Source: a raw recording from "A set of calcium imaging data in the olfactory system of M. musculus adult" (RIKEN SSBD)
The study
In vivo two-photon GCaMP imaging of the adult mouse olfactory system (sensory neuron cell bodies, their axon terminals in glomeruli, and mitral/tufted cells), made to compare activity during nasal airflow and during odors at several dilutions.

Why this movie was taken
It is one butyric acid trial (1:100, dilution inferred from the file name) in a living, tracheotomized mouse, with artificial sniffing, one cycle per 0.6 s (inferred). The cells carry GCaMP3 (brighter when calcium rises); the signal is inferred to be mitral/tufted cell dendrites in glomeruli. Both panels show the same 509 x 509 µm field. Left: fluorescence in gray. Right: dF/F against the mean of 48-53 s; black no change, red to yellow to white increases, blue to cyan decreases. 88 frames, 0.429 s apart, 3-frame running mean, 39.9-77.3 s of an 81 s recording. Stimulus times are not recorded; odor onset at about 55 s is inferred from sampled trials of the series. No motion or bleaching correction; detector offset not subtracted. The scan is too slow to resolve sniffs, and fast flicker or banding may be aliasing.

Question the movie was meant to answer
Does calcium signal change across this field around the inferred odor period, and if so where, when, in which direction and for how long?

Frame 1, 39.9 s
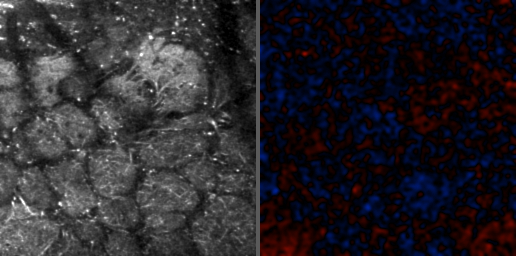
The mouse olfactory bulb's glomerular layer is at rest here, before the inferred butyric acid period. The rounded compartments are glomeruli, where sensory axons carrying one receptor type excite mitral and tufted cells. The GCaMP3 is probably in those cells' dendrites: fine processes fill each compartment, and in the largest, brightest glomerulus a thick trunk fans into a tuft. The darker rims are probably unlabelled juxtaglomerular cells and glia, and the dark bands crossing the dim region beyond the bright glomeruli are probably vessels.

In other work, odor binding depolarizes sensory neurons, whose glutamate drives calcium into the tufts, while periglomerular and short-axon cells supply inhibition. Butyric acid could therefore raise calcium in a few glomeruli and lower it in others. Sniffing airflow alone can also drive some sensory neurons, so the resting state need not be silent.

Relative to 48-53 s, most of the field shows only fine, mixed-sign noise. Calcium signal is slightly higher across the large bright glomerulus and in glomeruli at two corners of the field, and slightly lower in one neighbouring glomerulus. These glomerulus-sized offsets may be slow ongoing activity, but bleaching or slight drift could also produce them. Resting brightness differs between glomeruli, which may reflect expression or dendrite density as much as calcium.

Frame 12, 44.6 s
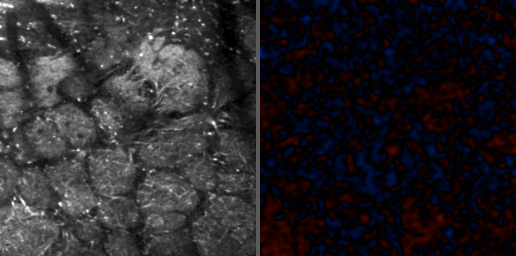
Before the inferred odor period, a cluster of neighbouring glomeruli goes through a brief, weak calcium rise and is back near baseline by 44.6 s. It builds from about 40.8 s, peaks near 42.5 s and has largely gone by 43.8 s. It is strongest in a small oval glomerulus beside the one that was slightly low at 39.9 s, and also fills much of a rounder glomerulus nearby, which fades first.

Because parts of the signal follow glomerular outlines, the dendritic tufts probably received a short bout of shared excitation, from airflow-driven sensory input or spontaneous bursting. Its partly band-like shape also fits sniff-locked activity aliased by the slow scan, so the order between glomeruli is not secure. The large bright glomerulus shows only a trace of its earlier offset.

The 39.9 s low reversed within a second, so bleaching cannot explain it. Resting activity thus already fluctuates, and an odor response must exceed this.

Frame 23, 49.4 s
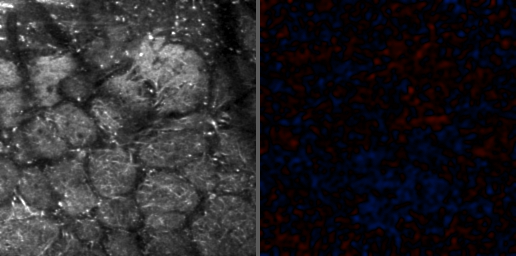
The dendritic tufts keep fluctuating weakly, with no sustained or field-wide response before the inferred odor period. Around 46-48 s, calcium rises by about 7% in the bundle of processes passing under the large bright tuft, rather than in the tuft itself, and by about 12% in the small oval glomerulus that was most active in the earlier bout. The rounder glomerulus joins weakly at 47.2-47.6 s, and these rises have mostly gone by 48.5 s. Another small glomerulus, just beneath the rounder one, instead dips at 45.5-46.3 s and recovers.

By 49.4 s a cluster of central glomeruli, including the rounder one, the one beneath it and the glomerulus that was low at 39.9 s, is about 3% low, while the small oval one is at baseline. That frame falls inside the 48-53 s reference, so the dip means only that they lie below their own average, not that inhibition has begun. Neighbours differing in sign and timing argue against bleaching alone. Airflow-driven or spontaneous input, perhaps shaped by local inhibition, is plausible, but aliased sniffing could produce the same alternation.

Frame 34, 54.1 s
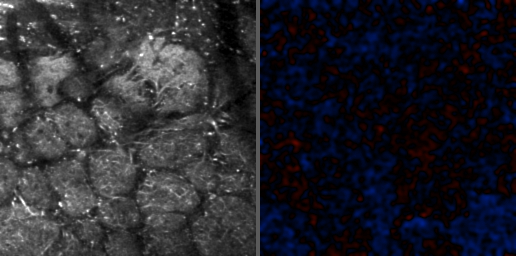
The glomeruli are still fluctuating one by one, and no odor-sized response has appeared by 54.1 s. At 50.2 s, dendritic calcium is weakly raised, by 3-6%, in the rounder glomerulus, a neighbour beside it and two large corner glomeruli, but low in the small oval glomerulus that led the earlier bouts. The field is nearly flat by 51.1 s. At 52.4 s a pair of adjoining glomeruli is raised, while the rounder glomerulus and one corner glomerulus have swung low.

Part of this alternation probably follows the sniffs. Through the resting period many glomeruli carry a faint rhythm of about 1.5 s, the period that a 0.6 s sniff should take on at this scan speed, while vessels and unresponsive tissue do not. The small oval and the corner glomeruli were scanned at nearly the same time yet had opposite signs at 50.2 s, so if both follow the sniffs they differ in sniff phase, as glomeruli do in other work. Spontaneous input and local inhibition could also contribute.

At 54.1 s the small oval and the corner glomeruli, one especially, are low, with a faint dip elsewhere. This lies outside the reference, but is comparable to earlier swings, so inhibition, reduced drive and slight bleaching or drift all remain possible.

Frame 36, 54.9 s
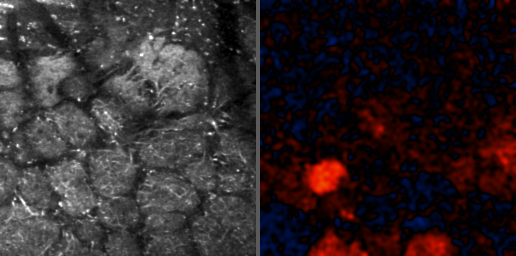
A selective set of glomeruli has switched on abruptly, the first change clearly beyond the resting fluctuations, and its timing fits the inferred odor onset. At 54.5 s the field is still near baseline. By 54.9 s dendritic calcium is up strongly, by about a third, in one compact glomerulus, by nearly a fifth in two at the field's edge and at the side edge, and faintly in the small compartment beside the large tuft's trunk. The running mean blurs the exact start.

Butyric acid probably activates sensory axons expressing matching receptors, whose glutamate excites the mitral/tufted dendrites there. The strongest rise stops sharply within what looked like one elongated compartment, so that is probably two adjoining glomeruli with different receptor inputs. Such sharp borders argue against movement or a general brightness shift.

The large bright tuft barely responds, so resting brightness does not predict odor drive. A corner glomerulus and the small oval one remain slightly low, as before the rise, so odor-evoked inhibition is not yet shown.

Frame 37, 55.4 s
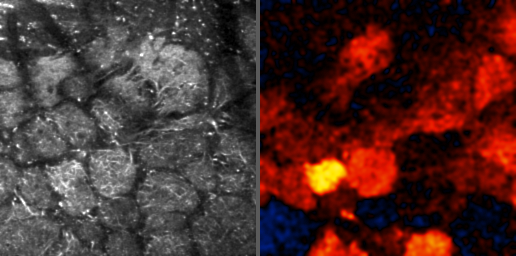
The odor-driven response is growing and drawing in more glomeruli. Dendritic calcium climbs further in the compact glomerulus, still the strongest, and in the two at the field's edge. The rounder glomerulus, nearly flat at 54.9 s, now fills to its border. A dim glomerulus beyond the large tuft and another on the tuft's far side also join, each up by about a quarter. The raw fluorescence brightens in the fine processes of the compact and rounder glomeruli.

These two lie on nearly the same scan lines, so scan timing does not explain the lag. The later one may have receptors with lower affinity or a later sniff phase; the running mean leaves the delay uncertain.

The bundle of processes under the large tuft also rises, probably as excited dendrites pass through it, while the tuft itself rises only weakly and unevenly. One large corner glomerulus is now about 5% below baseline; the other is still mixed around zero. Inhibition through periglomerular or short-axon cells is plausible, but both corners had already dipped nearly this far at 54.1 s, so reduced drive or resting fluctuation remains possible.

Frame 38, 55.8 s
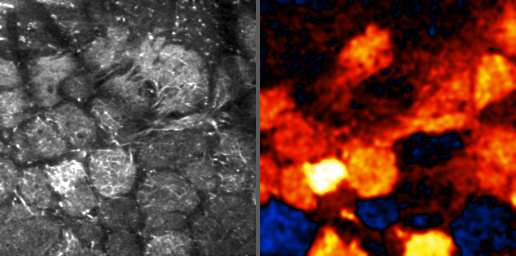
The odor response is both strengthening and splitting into opposite signs. The mitral/tufted dendrites of the compact glomerulus now reach the top of the dF/F scale and brighten plainly in the raw image, while the compartment adjoining it stays weak. The rounder glomerulus and those at the edges also climb. Several glomeruli on the compact one's far side, only faintly raised before, now fill out to their own borders, so weaker inputs are probably joining. Receptor input accumulating over sniffs, slow GCaMP3 kinetics and the running mean could all contribute to this gradual growth.

The dim glomerulus beyond the large tuft carries a raised tail, probably its dendrites leaving toward deeper layers.

Calcium meanwhile falls further in both corner glomeruli and the small glomerulus beneath the rounder one, and starts to fall in the larger oval glomerulus just under the raised dendrite bundle, which was near baseline at 55.4 s. These falls beside rising neighbours fit odor-linked suppression. Inhibition through periglomerular or short-axon cells is one route, but in other mouse work suppressed mitral/tufted calcium nearly always came with reduced glutamate input (PMC8059884), so loss of sensory drive is at least as likely.

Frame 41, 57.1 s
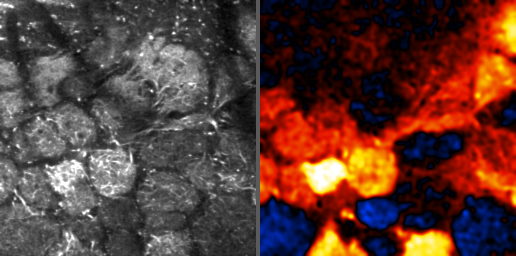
The odor response has passed from recruitment into divergence: some mitral/tufted tufts hold their calcium while one shuts off. The dim glomerulus beyond the large tuft peaks near 56% at 56.2 s, then falls to about 10% by 57.1 s, visibly dimming in the raw image, and its dendritic tail fades too. The compact glomerulus and those at the edges stay high, so the odor drive has not ended everywhere. The rounder glomerulus is just past its 56.2 s peak, and the dendrite bundle loses about a third of its rise.

Because the dim tuft and its tail fall together while others persist, its cells probably lost net excitation, through receptor adaptation, presynaptic suppression of sensory axons or postsynaptic inhibition. Aliased sniffing is less likely after averaging, but a repeating return would revive it.

Calcium drops further, to about 15% below baseline, in the small glomerulus beneath the rounder one. The small compartment beside the large tuft's trunk, weakly raised until 56.2 s, now slips just below baseline, so it too may have lost a brief early drive. The corner glomeruli and the larger oval glomerulus stay low, which favours sustained suppression over brief fluctuation.

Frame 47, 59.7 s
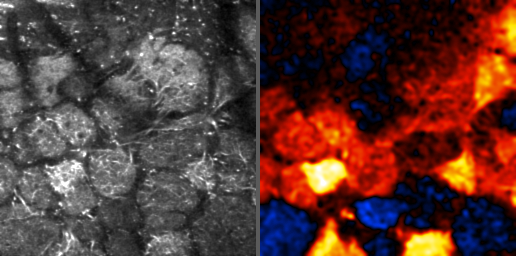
The odor response is being redistributed between glomeruli: one recruits late while another winds down. Beyond the larger oval glomerulus, a wedge-shaped tuft begins to climb just after 57.1 s, stands apart from its weakly raised surroundings by 58.0 s, and reaches about 73% by 59.2 s, with its fine processes brightening in the raw image. Slow odor build-up at weakly sensitive receptors, or release from inhibition, could explain a start more than two seconds after the first responders; slowly facilitating glutamate input is known in other mitral/tufted glomeruli (PMC8059884). An odor-off response cannot be excluded without stimulus times.

The rounder glomerulus instead falls steadily, fastest before about 58.4 s, but stays above baseline. The dendrite bundle weakens too. Adaptation or growing inhibition is plausible, while the compact and field-edge glomeruli stay high, so no general shutdown has begun.

The larger oval glomerulus under the bundle recovers from its dip and reaches about 9% above baseline by 59.7 s, so its early suppression has turned into weak excitation. The compartment beside the large tuft's trunk dips about 6% and also recovers. The small glomerulus and one corner glomerulus stay low; the other corner's low eases. The dim glomerulus that shut off earlier now dips about 5% below baseline, probably a weak undershoot.

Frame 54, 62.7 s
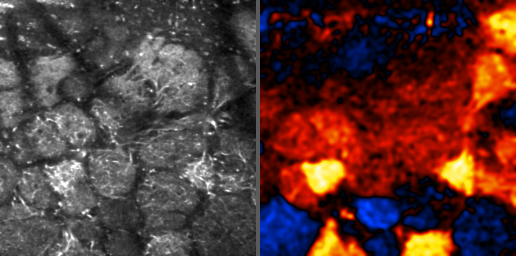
The odor map keeps redistributing, with late-recruited tufts gaining while early responders fade. The wedge-shaped tuft climbs again, to about 105% by 62.3 s, and now rivals the compact glomerulus, which has lost at least a quarter of its peak signal. Continued summation at weakly sensitive receptors or release from inhibition could drive this late gain. The rounder glomerulus falls until it merges with its weakly raised surroundings, most clearly after 60.5 s, consistent with continuing adaptation or inhibition.

The larger oval glomerulus keeps climbing, from about 9% to 21%, so a tuft that was suppressed early in the response is now excited. The compartment beside the large tuft's trunk makes the same reversal, later and more weakly. Slow recruitment or release from suppression could explain both. A small sideways tissue shift near 61.8 s gives bright puncta in the dim region paired gains and losses, but the larger oval began rising before it, so movement does not explain this gain. The dendrite bundle meanwhile loses its distinct signal.

The small glomerulus beneath the rounder one and both corner glomeruli stay low, one corner more deeply, so suppression persists alongside sustained excitation.

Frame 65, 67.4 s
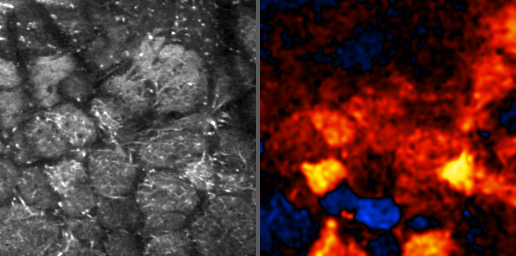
The strongest tufts stay high until about 66.6-67.0 s while two late glomeruli keep gaining, then the odor response begins to collapse. The larger oval glomerulus reaches about 30%, and the compartment beside the large tuft's trunk climbs from about 12% to 29%, so both, suppressed early, are now clearly excited. The wedge-shaped tuft levels off near 110-120%.

By 67.4 s calcium drops in the compact glomerulus, the wedge-shaped tuft and the field-edge glomeruli, although all stay raised, while both corner glomeruli climb back to near or just above baseline. Loss of shared odor drive, probably odor offset, would explain opposite signs relaxing at once; bleaching or a general brightness change would not. Slow GCaMP3 decay and the running mean may blur the start.

Recovery is not uniform. The compartment adjoining the compact glomerulus, edging low since about 64.4 s, now falls clearly below baseline, and the small glomerulus beneath the rounder one stays suppressed at about -16%. Inhibition outlasting excitation is one possibility. In the pair above the compact glomerulus, one half fades while the other stays raised.

The paired puncta changes fade by 64.4 s while the larger oval glomerulus keeps rising, which again separates its gain from movement.

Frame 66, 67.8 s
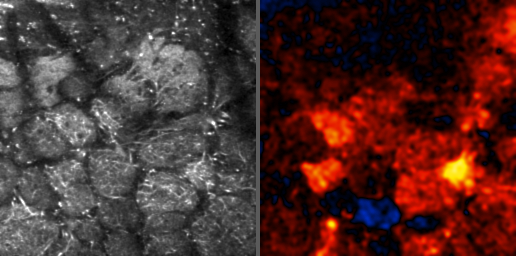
The collapse is accelerating unevenly, as expected if shared odor drive has ended. Dendritic calcium drops steeply in the compact glomerulus, whose processes dim in the raw image, and in the two field-edge glomeruli. In one of these the tuft is reduced to a narrow strip, but a spot about 20 µm wide at the apex where its processes converge still holds about 66%. Its size suggests a cell body, perhaps a tufted cell, that clears calcium more slowly than its dendrites. The wedge-shaped tuft loses only a little, so its cells probably still receive excitation or clear calcium more slowly; it was also among the last to recruit.

Suppression is lifting in parallel. Both corner glomeruli pass through baseline and reach 8-11% above it, more than in any resting fluctuation seen here, so this looks like rebound rather than simple recovery. The dim glomerulus beyond the large tuft returns to baseline. The compartment adjoining the compact glomerulus also recovers most of its dip, so any inhibition there does not outlast the excitation by long. The low in the small glomerulus beneath the rounder one is roughly halved.

Against the general fall, the oval glomerulus beside the wedge-shaped tuft brightens out to its border. Release from inhibition or an off response could cause this, but it must persist to count.

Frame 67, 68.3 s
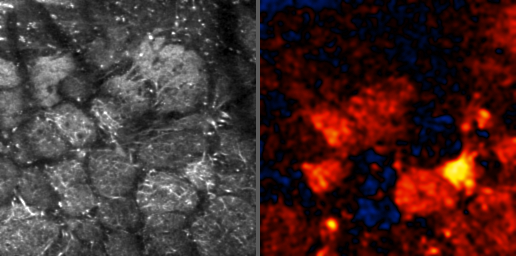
The odor-linked excitation keeps draining away, now mainly from weakly raised tissue. Calcium in the larger oval glomerulus falls to about baseline, the dendrite bundle beside it dips patchily below, and the raised zone beyond the wedge-shaped tuft fades steeply. The rounder glomerulus, an early responder, also slips below baseline in patches. Withdrawal of odor drive is the simplest cause. Inhibition outlasting excitation could add an undershoot, but so shallow a dip may be ordinary resting fluctuation.

The suppressed glomeruli move the opposite way. The small one beneath the rounder glomerulus becomes shallower, to about -5%, so its suppression is probably lifting. Both corner glomeruli reach 10-14% above baseline, beyond their resting range, consistent with rebound excitation after the suppression lifts, or with sensory input returning.

The wedge-shaped tuft and the compact glomerulus barely change. The oval glomerulus beside the wedge stays raised and stands out more as its neighbours fall, as does tissue around the large tuft's trunk. The soma-sized spot at the apex of one field-edge glomerulus stays near 67% although its tuft has fallen to about 10%. Frame averaging overlaps these moments, so an off response remains unproven.

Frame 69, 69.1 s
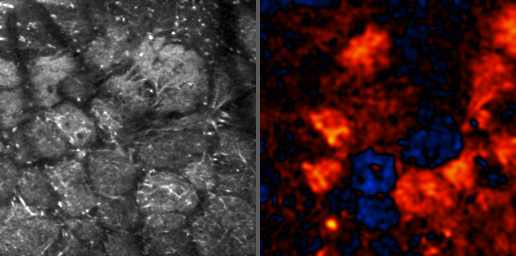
The odor response gives way to a new opposite-signed pattern rather than simple decay. The dim, tailed glomerulus beyond the large tuft, shut off since 57.1 s, switches back on: calcium is faint at 68.7 s, then fills its compartment and converging dendrites by 69.1 s, at about 31%. A glomerulus on the large tuft's other side and one at the field's edge, both excited during the odor period and nearly drained by 68.3 s, also rise again, and the former brightens in the raw image. The large tuft between them stays near baseline, arguing against a general brightness shift. Rebound after lifted inhibition or an odor-off response could explain this, but resumed airflow drive or aliased sniffing remain possible.

Meanwhile, calcium falls below baseline throughout the rounder and larger oval glomeruli, to about -8% and -5%. These dips now exceed resting fluctuation, so lingering inhibition or lost drive fits better. The small glomerulus beneath the rounder one stays at about -7%, less than half as low as before the collapse, so only part of its suppression remains. The corner glomeruli ease back from their overshoot. The wedge-shaped tuft finally drops sharply while its oval neighbour holds, probably because their inputs or inhibition differ.

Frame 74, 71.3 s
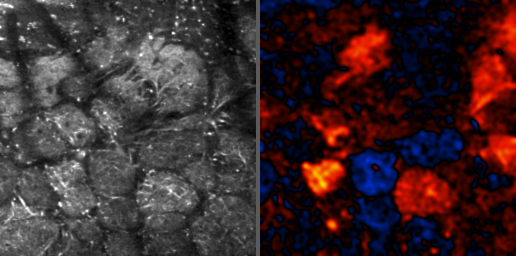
The system is settling into a sustained post-odor pattern instead of returning to rest. The wedge-shaped tuft loses most of its remaining calcium by 69.6 s and is near baseline by about 70.9 s, so its late odor drive has ended. Its oval neighbour stays raised to its border, now for over three seconds, which meets my persistence test and favours a lasting off response or release from inhibition over averaging.

The compact glomerulus reverses: after collapsing, its calcium climbs from about 70.0 s and its processes brighten again in the raw image. Slow GCaMP3 decay cannot explain renewed growth; rebound or resumed airflow drive could. The active half of the pair above it shrinks instead, so recovery differs between neighbours.

The tailed glomerulus and the one across the large tuft hold, the latter gaining a raised process-like extension. This steadiness makes aliased sniffing less likely. The rounder, larger oval and small glomeruli stay low, consistent with lingering inhibition or reduced drive.

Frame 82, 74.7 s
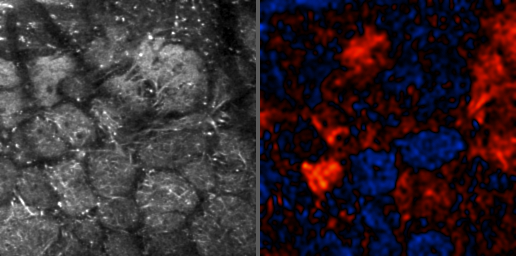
The post-odor excitation is now winding down, each glomerulus on its own schedule, while suppression persists and shifts between glomeruli. The oval glomerulus beside the former wedge-shaped tuft dims from 71.7 s and by 73.4 s keeps only patchy calcium around a small central focus. The raised patch at the side edge fades gradually, from about 35% at 71.3 s to 19% by 74.7 s. The compact glomerulus stays high until about 73.0 s, then eases. So the pattern I called sustained was a transient lasting several seconds in these tufts, as a decaying off response or rebound would be; steadily resumed airflow drive explains their fading less well. The soma-sized spot at the apex of one edge glomerulus also fades, from about 44% to 13%, long after its tuft drained.

The tailed glomerulus loses most of its dendritic tail but keeps calcium in its tuft. The one across the large tuft keeps its raised process and weakens only late.

The larger oval glomerulus becomes more evenly low. The two field-edge glomeruli that were among the first responders slip below baseline, one reaching about -7%, as if strongly driven tufts undershoot through inhibition, reduced drive or adaptation. The rounder and small glomeruli do not deepen in step, so bleaching alone is unlikely; local inhibition or reduced sensory drive remain plausible.

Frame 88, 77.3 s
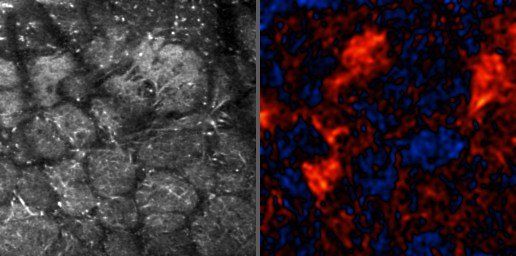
The bulb ends the movie without settling: post-odor excitation and suppression both weaken, then several tufts tick up in the last two frames. From 74.7 to about 76.4 s, calcium eases in the compact and tailed glomeruli and the one across the large tuft, while the oval glomerulus fades to baseline. The compartment adjoining the compact glomerulus dips, and the rounder and small glomeruli stay low.

By 77.3 s the three still-active tufts rise by about 8-12%, the tailed one regaining its dendritic tail, and most lows become shallower; the small glomerulus is back near baseline. Resumed airflow drive or spontaneous input shared between glomeruli could produce this, and the flat large tuft argues against a general brightness shift. But these tufts already carry a ripple of about 1.5 s, as expected from aliased sniffs, with swings of about 5-7% in the same tufts. Two frames are therefore too few to call renewed excitation, and a decaying off response or rebound still fits.

The larger oval glomerulus and one of the early-responding glomeruli at the field's edge remain low, so lingering inhibition or reduced drive may outlast the main response by about ten seconds.

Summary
In the olfactory bulb, each glomerulus collects sensory axons of one receptor type, which excite mitral/tufted dendrites while local interneurons inhibit them. GCaMP3 here probably reports calcium in those dendrites. Until 54.5 s, glomeruli fluctuated weakly and individually, partly with a 1.5 s ripple expected from aliased sniffs. By 54.9 s, calcium had risen sharply in the compact glomerulus and two at the field's edge. More joined by 55.8 s, while both corner glomeruli and the small one beneath the rounder glomerulus fell. The pattern then kept changing: the tailed glomerulus shut off by 57.1 s, the rounder one faded after 56.2 s, the wedge-shaped tuft recruited just after 57.1 s and levelled off by about 63.5 s, and the larger oval glomerulus turned from suppressed to excited. From about 67 s, much excitation collapsed and the corners rebounded briefly above baseline, as expected if odor drive ended. A different set then rose, including the oval, tailed and compact glomeruli, the last two recovering after earlier decline. These rises waned unevenly, and a few glomeruli stayed low.

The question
Largely yes. Calcium clearly changes, and in both directions. Rises begin at 54.5-54.9 s, follow glomerular borders and last from about two seconds (tailed glomerulus) to over twelve (compact glomerulus). Lows are clear by 55.8 s and lift in the corner glomeruli by about 68 s; the small one recovers most of its low then and the rest by the end. The frames at 54.9 and 59.7 s show the response; 68.3 and 77.3 s show the altered aftermath. Neighbours with opposite signs and different timing argue against bleaching, movement or a general brightness change. Two other butyric acid trials of the same field repeat nearly the same sequence at the same times, whereas the resting fluctuations do not repeat, so the response is locked to the trial's stimulus. Without recorded stimulus times or an airflow-only control, the odor's own share in each change is not proven, and sniff-scale timing is unresolved.

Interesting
1. The tailed glomerulus rises briefly, shuts off by 57.1 s, dips, then returns by 69.1 s with its dendrites, in all three trials. It could combine a transient on response with rebound or off excitation. The sequence is clear, the cause uncertain. Test: logged valve times and varied odor duration, imaging sensory axons and mitral/tufted dendrites together.

2. The wedge-shaped tuft starts over two seconds after the first responders and takes several more to peak. The larger oval glomerulus dips by about 4%, climbs to about 30%, then falls below baseline after the collapse. Slow input at weakly sensitive receptors or release from inhibition could explain these courses. I am confident of the order, which repeats, not the mechanism. Test: a dilution series, and local GABA receptor blockade.

3. The small glomerulus beneath the rounder one sinks to nearly -20% during the response, recovers to about -7% at the collapse and stays slightly low almost to the end, while the corners overshoot by 10-14%. Elsewhere, suppressed mitral/tufted calcium mostly follows reduced glutamate input (PMC8059884), so lost sensory drive is a strong alternative to inhibition. Test: glutamate imaging of sensory input, airflow-only and no-airflow trials, and silencing periglomerular or short-axon cells.

